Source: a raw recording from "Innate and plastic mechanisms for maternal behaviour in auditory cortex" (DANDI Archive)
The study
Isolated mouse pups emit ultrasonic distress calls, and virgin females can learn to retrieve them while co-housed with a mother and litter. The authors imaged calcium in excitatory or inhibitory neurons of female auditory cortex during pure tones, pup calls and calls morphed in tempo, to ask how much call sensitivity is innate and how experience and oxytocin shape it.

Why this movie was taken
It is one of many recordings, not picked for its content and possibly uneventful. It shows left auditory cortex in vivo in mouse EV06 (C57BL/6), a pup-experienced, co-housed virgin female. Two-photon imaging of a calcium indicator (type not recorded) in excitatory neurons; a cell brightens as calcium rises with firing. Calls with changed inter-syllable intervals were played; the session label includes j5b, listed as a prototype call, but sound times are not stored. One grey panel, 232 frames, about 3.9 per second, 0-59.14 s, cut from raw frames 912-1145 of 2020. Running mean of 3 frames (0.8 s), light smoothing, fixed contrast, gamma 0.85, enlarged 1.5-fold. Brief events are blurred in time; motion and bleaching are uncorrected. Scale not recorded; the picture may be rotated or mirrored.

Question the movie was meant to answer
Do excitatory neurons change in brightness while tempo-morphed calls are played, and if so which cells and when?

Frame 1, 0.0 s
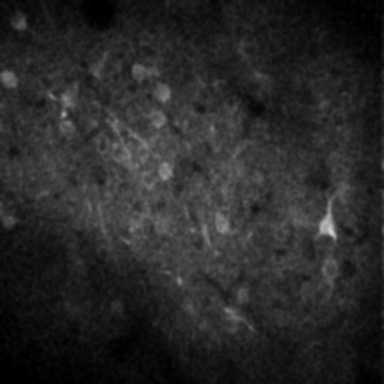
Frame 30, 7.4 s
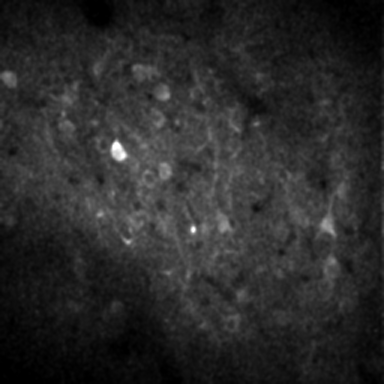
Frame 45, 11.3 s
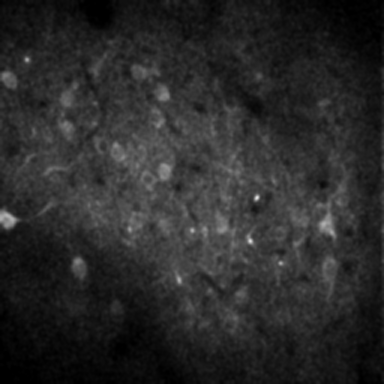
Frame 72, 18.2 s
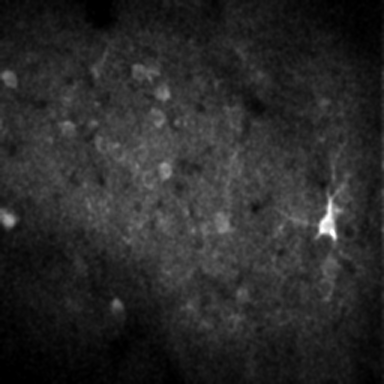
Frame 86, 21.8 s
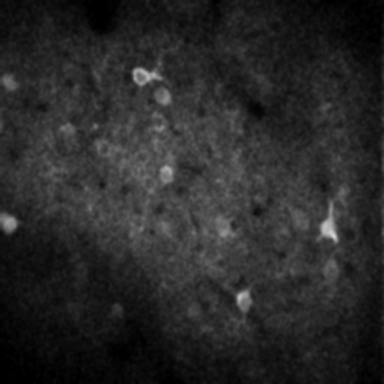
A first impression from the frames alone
A small neurite spot beside the tapered neuron flares near every one of its six beats, often before the soma. Frames: what looks like the same spot is bright at 0.0, 11.3-11.8, 22.8, 32.0 (as the lower part of the margin neurite), 42.2-42.8 and 54.0 s. The soma events begin near 2, 12, 22.5, 32.8, 42.6 and 53 s. At about 11.5, 32 and 42.2 s the spot is bright while the soma is still dim; near 54 s it comes with or after the soma. The notes treated these flares separately and did not link them. Inference: it may be a dendritic segment of this neuron receiving the recurring input before the soma fires, or a bouton or dendrite of another cell on the same schedule. If it is this neuron's dendrite, a dendritic event leading the somatic burst would differ from passive back-propagation.

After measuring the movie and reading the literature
A neighbour's neurite, probably not this cell's dendrite
A tiny bright spot beside one auditory-cortex neuron does flare near all six of that neuron's events in this clip, but in two more recordings of the same field the two often part ways while the spot keeps step with a process 87 pixels away (11 of 13 clear flares over the three clips), so it probably belongs to another cell.

Two checks the finding asks for could not be run: the timing on unaveraged frames and tracing in a z-stack. Which cell owns the spot is therefore inferred from activity.

The first reader saw something real. A fixed spot beside the tapered neuron flares six times in the clip, each time near one of the neuron's six calcium events. It rises first in four, ties in one and follows in one. The averaging window is symmetric and 0.8 s wide, so it cannot have made leads of 1 to 3 s.

The proposed meaning, that this is the neuron's own dendrite receiving input before the soma fires, is not supported. The neuron's thick dendrite rises in all 11 of its larger events over three recordings of the field; the spot lacks a clear new rise in five. In two of these an earlier flare could hide a small one, leaving three clean failures. Conversely, in 8 of 15 scorable flares the soma is flat just after the spot brightens.

The spot instead keeps company with a process 87 pixels away. Their correlation is 0.81, 0.88 and 0.85 in the three recordings, and 11 of 13 clear spot flares coincide with its flares, as do all 11 of its own clear flares. The lowest correlation over the three recordings is 0.85 for that process and 0.16 for the tapered soma. The simplest reading is two pieces of one other neuron whose soma is out of plane. It is not proof: 28 of 150 active places in the field have a distant partner at 0.68 or above, and the process also flared without the spot at 36.6 s in the main movie.

Some evidence goes the other way. Spot and soma are paired more than chance: 13 of 17 flares against 6.2 expected, and six fall within half a second against 1.7. A common schedule explains part of this. Soma onsets hold one phase of a 40-frame cycle in all three recordings (18 events, R 0.86), probably the sound-trial period, though sound times are not stored. The spot holds that phase only weakly (R 0.45), so shared or direct input remains possible. What fails is the lead: 7 of 17 flares against 4.5 expected, p 0.16, and 3 of 11 against 3.1 outside this clip. The perfect pairing of six of six partly reflects which minute was cut out.

Overlapping processes of other neurons are a recognised source of apparent local dendritic events (PMC6974354), while independent dendritic events do exist but are rare (PMC6821494). The source paper could not be read. The count is one spot, one neuron, one mouse.

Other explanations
- Tapered neuron's own dendrite with local events (about 5%). For: adjacency; 13 of 17 paired; 4 of 6 leads in this clip. Against: 3 clean soma events with no spot rise, a soma flat just after 8 of 15 flares, minimum r 0.16, and a distant partner at 0.85.
- Bouton or dendrite of a cell that drives, or shares input with, the tapered neuron (driving: about 6%). For: above-chance pairing and coincidence. Against: offsets of -0.3 to 3.1 s in this clip, too variable and long for one synapse; lead count at chance over 17 flares (7 against 4.5, p 0.16).
- Motion, focus or soma bleed-through (about 1%): registered traces; flares with a flat soma.
- Averaging, projection, excerpt: the centred 0.8 s mean cannot create 1-3 s leads, but blurs those under 0.5 s. No z-projection is described, yet a single optical section can merge overlapping processes. Excerpting matters: 6 of 6 paired in this 59 s piece of 2020 frames, 7 of 11 in the other two clips, so 'every beat' is partly the choice of clip.
- Different structures counted as one (<1%): same position at each flare.

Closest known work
- Nearest: PMC6974354 (opened, matching passages). V1 layer 5: tuft branches of one neuron correlate at r>=0.92, branch-specific activity is rare, and regions overlapping other neurons' dendrites were a recognised problem. Same: apparent local event explained by another cell's process. Differs: cells were identified there; here activity alone. Nothing of general interest is left as new.
- PMC6821494 (opened, matching passages): motor cortex, most dendritic transients coincide with global events; independent ones rarer in layer 2/3 than layer 5 tufts. So independent events exist, and this rival is not excluded in principle.
- PMC9233502 (not opened): auditory cortex tuft and basal dendrites after fear learning.
- PMC5823956 (not opened): surrounding neuropil contaminates cell signals.

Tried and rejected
- My first draft said 3-4 of 7 flares in 469 lacked a soma event within 2 s, that every spot flare had a partner flare, and that the spot was dark in all soma bursts. Rechecked: 2 of 7 lack one from -0.5 to +3.2 s; 11 of 13 by a strict threshold; only 3 clean bursts, and the spot is faintly visible in frame 72 of 469.
- Segment at (193,335) below the soma follows the spot (r 0.66-0.73) but is weak and overlaps basal processes; not relied on.
- Parent soma: left-edge cell r 0.50, 0.32, 0.13 and cell B 0.35, -0.02, 0.36; rejected. None found in the plane.
- First ROI for the ascending process missed it.

